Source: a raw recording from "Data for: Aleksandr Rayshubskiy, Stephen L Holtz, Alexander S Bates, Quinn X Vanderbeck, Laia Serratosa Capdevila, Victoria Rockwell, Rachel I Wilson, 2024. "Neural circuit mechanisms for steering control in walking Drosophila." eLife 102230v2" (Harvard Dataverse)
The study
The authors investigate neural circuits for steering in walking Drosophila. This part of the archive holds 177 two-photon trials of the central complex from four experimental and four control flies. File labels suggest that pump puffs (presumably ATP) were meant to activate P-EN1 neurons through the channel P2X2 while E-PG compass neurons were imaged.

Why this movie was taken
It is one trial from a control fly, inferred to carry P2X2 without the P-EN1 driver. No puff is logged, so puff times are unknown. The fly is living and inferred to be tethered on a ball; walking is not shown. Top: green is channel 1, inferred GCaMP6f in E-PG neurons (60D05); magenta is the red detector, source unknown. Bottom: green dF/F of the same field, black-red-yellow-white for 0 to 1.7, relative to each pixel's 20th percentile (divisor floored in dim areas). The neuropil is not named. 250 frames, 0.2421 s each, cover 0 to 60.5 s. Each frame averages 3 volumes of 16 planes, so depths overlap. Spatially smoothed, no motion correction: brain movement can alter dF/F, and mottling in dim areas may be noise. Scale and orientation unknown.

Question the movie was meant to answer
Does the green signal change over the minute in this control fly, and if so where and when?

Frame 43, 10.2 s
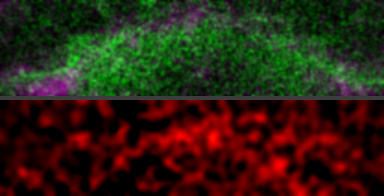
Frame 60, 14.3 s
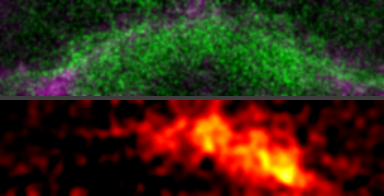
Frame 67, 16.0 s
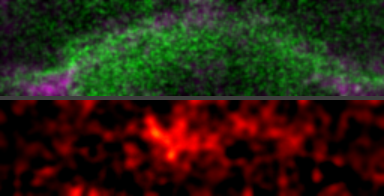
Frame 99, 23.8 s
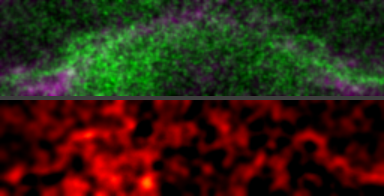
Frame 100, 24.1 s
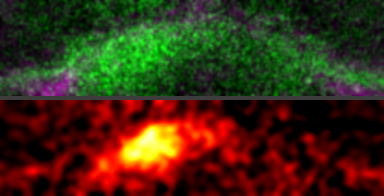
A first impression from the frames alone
Depth of suppression in the visible wedges may reveal whether a hidden bump exists. Seen: when activity occupies the crown and far flank (6.8, 8.5, 50.1 and 50.3 s) the near flank is almost uniformly black, below its own low baseline. In the quiet frames at 5.1, 38.6 and 60.5 s it is only mottled. At 55.2 s, with the curved strip bright, a black zone is again present inside the near flank. Known: the compass network has broad inhibition that lets one group of E-PGs dominate. Inference: a deep floor would mean a strong bump somewhere, even below the field, whereas a shallow mottled level would mean a globally weak bump. By that reading many quiet spells are true weakening, and the gap near 55 s is a hidden bump.

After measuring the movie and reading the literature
Dark opposite ring cannot prove a hidden bump
When this fly's compass activity moves to one side of the ring, the other side really does dim, but in the one nearly full ring tested equally dark spells occurred with no strong activity anywhere visible, so the dimming alone cannot show that a bump is hidden outside the picture.

The fly's compass neurons carry a bump of activity around a ring, and this movie shows only its upper part. The first reader saw the near flank go black when the bump was on the far side, and proposed that the depth of the darkness tells whether a bump exists out of sight.

Two limits come first. The same-fly test with the ventral ring visible could not be run, because no opened trial of fly 02 shows it well. And inhibition is not measured here: only calcium is seen, without walking.

The dimming is seen. Raw near-flank signal is 75-85 in the named far-flank frames and 95-100 in the named quiet ones. In this movie 6 of 7 far runs lie below the median quiet run, modest by itself (p=0.03, or 0.10 with a narrower definition); in three other trials of the fly 39 of 40 do. It deepens with far-bump strength in 4 of 4 trials. Averaging over depth, or spill from the active crown, could change its size and shape, and axial motion was not measured; clipping only exaggerates it.

The rule built on it fails where it can be tested. In fly 17, with a nearly full ring, 63 frames had the deepest floors: 23 had a strong bump and 24 had no sector above 0.35 dF/F, no rarer than in the whole trial. Floor and bump strength were not significantly related (rho -0.11, p=0.14). Some link exists: all five ventral-bump runs had a darker dorsal ring than all 19 quiet runs, and five of eight sectors dimmed with opposite activity. In fly 02 the reverse effect, far flank dimming under near bumps, was at most 5%, present by a graded test in two of four trials and absent at run level in three. So the floor is a biased clue, not a detector, and shallow floors do not prove true weakening. This rests on one full-ring trial in another fly and genotype.

Why the near flank dims is untested. Loss of weak activity low on that flank fits a fall that is largest in the bottom rows in 4 of 4 trials, but crown spill and broad inhibition can produce it too.

The 55 s gap gains no support from darkness: 4 of 20 quiet runs have a darker patch, and the other four strip runs show none. A hidden bump there remains possible because the bottom edge is brighter across five strip runs (p=0.003), although each is inside the quiet range, and a similar strand follows ventral bumps in fly 17.

Competition through global inhibition is standard in models of this network (PMC12321575). The source paper does not analyse floor depth in the passages read.

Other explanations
1. Floor depth reads out a bump anywhere (the first reader's rule), as a usable detector: about 15%. A partial link is real. FOR: in fly 17 all 5 ventral-bump runs have a darker dorsal ring (17.8-19.2) than all 19 quiet runs (20.1-29.2), p=0.0008, though quiet values can include weak dorsal activity; 5 of 8 sectors dim with opposite activity after circular shifts (p=0.005-0.047), the other 3 do not (p=0.07-0.18); reverse dimming in 2 of 4 fly-02 trials by graded test. AGAINST: 24 deep-floor frames with no strong sector; in frames 171-179 three adjacent sectors are 0.79-0.82 of quiet with peak dF/F at most 0.26.
2. Broad inhibition dims the near flank (about 40%, overlaps with the kept mechanism): amplitude scaling for it; weak reverse direction against, but the dim far flank (55 vs 94 baseline) may have little room to fall.
3. Hidden bump near 55 s (about 45%), on other grounds. FOR: bottom edge brighter in 5 strip runs (87.9 vs 76.6, p=0.003) and right nerve tract brighter (p=0.019); left strand brightens with ventral bumps in fly 17 (101 vs 74; rho 0.67). AGAINST: every strip run's bottom value (83-92) lies inside the quiet-run range (67-92); the strand also follows the left wedge (rho 0.51); different fly and view; fly-02 lower-field trials gave no clear match.
4. Calcium tail as sole cause: about 5%. It raises early quiet values (rho -0.55).
5. Clipping, motion, focus or bleaching as sole cause: about 5%. Axial motion was not measured.

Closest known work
Nearest opened: PMC12321575 (passages). Same: E-PG network treated as a ring attractor in which each E-PG excites neighbours and drives global inhibition; bump amplitude and width vary. Different: bridge imaging, and no use of the floor to find an unseen bump in the passages read. Left as new: only the check that floor depth is a poor detector, from one nearly full ring.
PMC5440168 (passages): E-PG and P-EN imaging; bump amplitude varies with angular velocity; the model needs recurrent inhibition (onto P-ENs). No floor test in the passages read.
PMC12279373 (passages): source paper, same preparation; bump position and jumps, not floor depth.
PMC9477501 (opened by search words; passages returned concerned bump vectors only).
PMC6150698 (abstract only, not opened).
PMC4704792 and PMC8356802 (guessed ids, not in the open collection) and PMC5320684 (guessed id, an unrelated paper): primary papers on E-PG ring dynamics could not be checked.

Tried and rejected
- dF/F darkness as evidence: clips at zero, so raw green used.
- Projection and averaging: each frame averages 16 planes and 3 volumes, so the near flank mixes depths and crown spill is possible. This could alter the size and row gradient of the dimming, but not easily its repeat across four trials. The field cut is itself why the ventral ring is unseen. Axial motion untested; right nerve tract changes little (76.0 vs 72.8 main; slightly up in the other three).
- Fly-17 deep floor chosen by lowest sectors (AUC 0.70, 41% strong, 33% weak) could favour noise, so repeated with split-half pixels (AUC 0.69 strong vs rest, 37% strong, 38% weak).
- Plain Spearman p values: frames are autocorrelated; replaced by circular shifts. Three of eight fly-17 sectors lost significance.
- Direct search for the hidden bump in fly-02 trials with a field about 30 px lower: ventral rows dim (medians 18-25, maxima 26-40), strip-residual maps mostly picked near-flank bumps. Inconclusive.
- Bump strength vs floor within far events (rho -0.52, 27 frames, 7 runs): too few independent events.
- Fly 04 trial 13: left floor vs right flank rho 0.07, p=0.47; far signal too small.

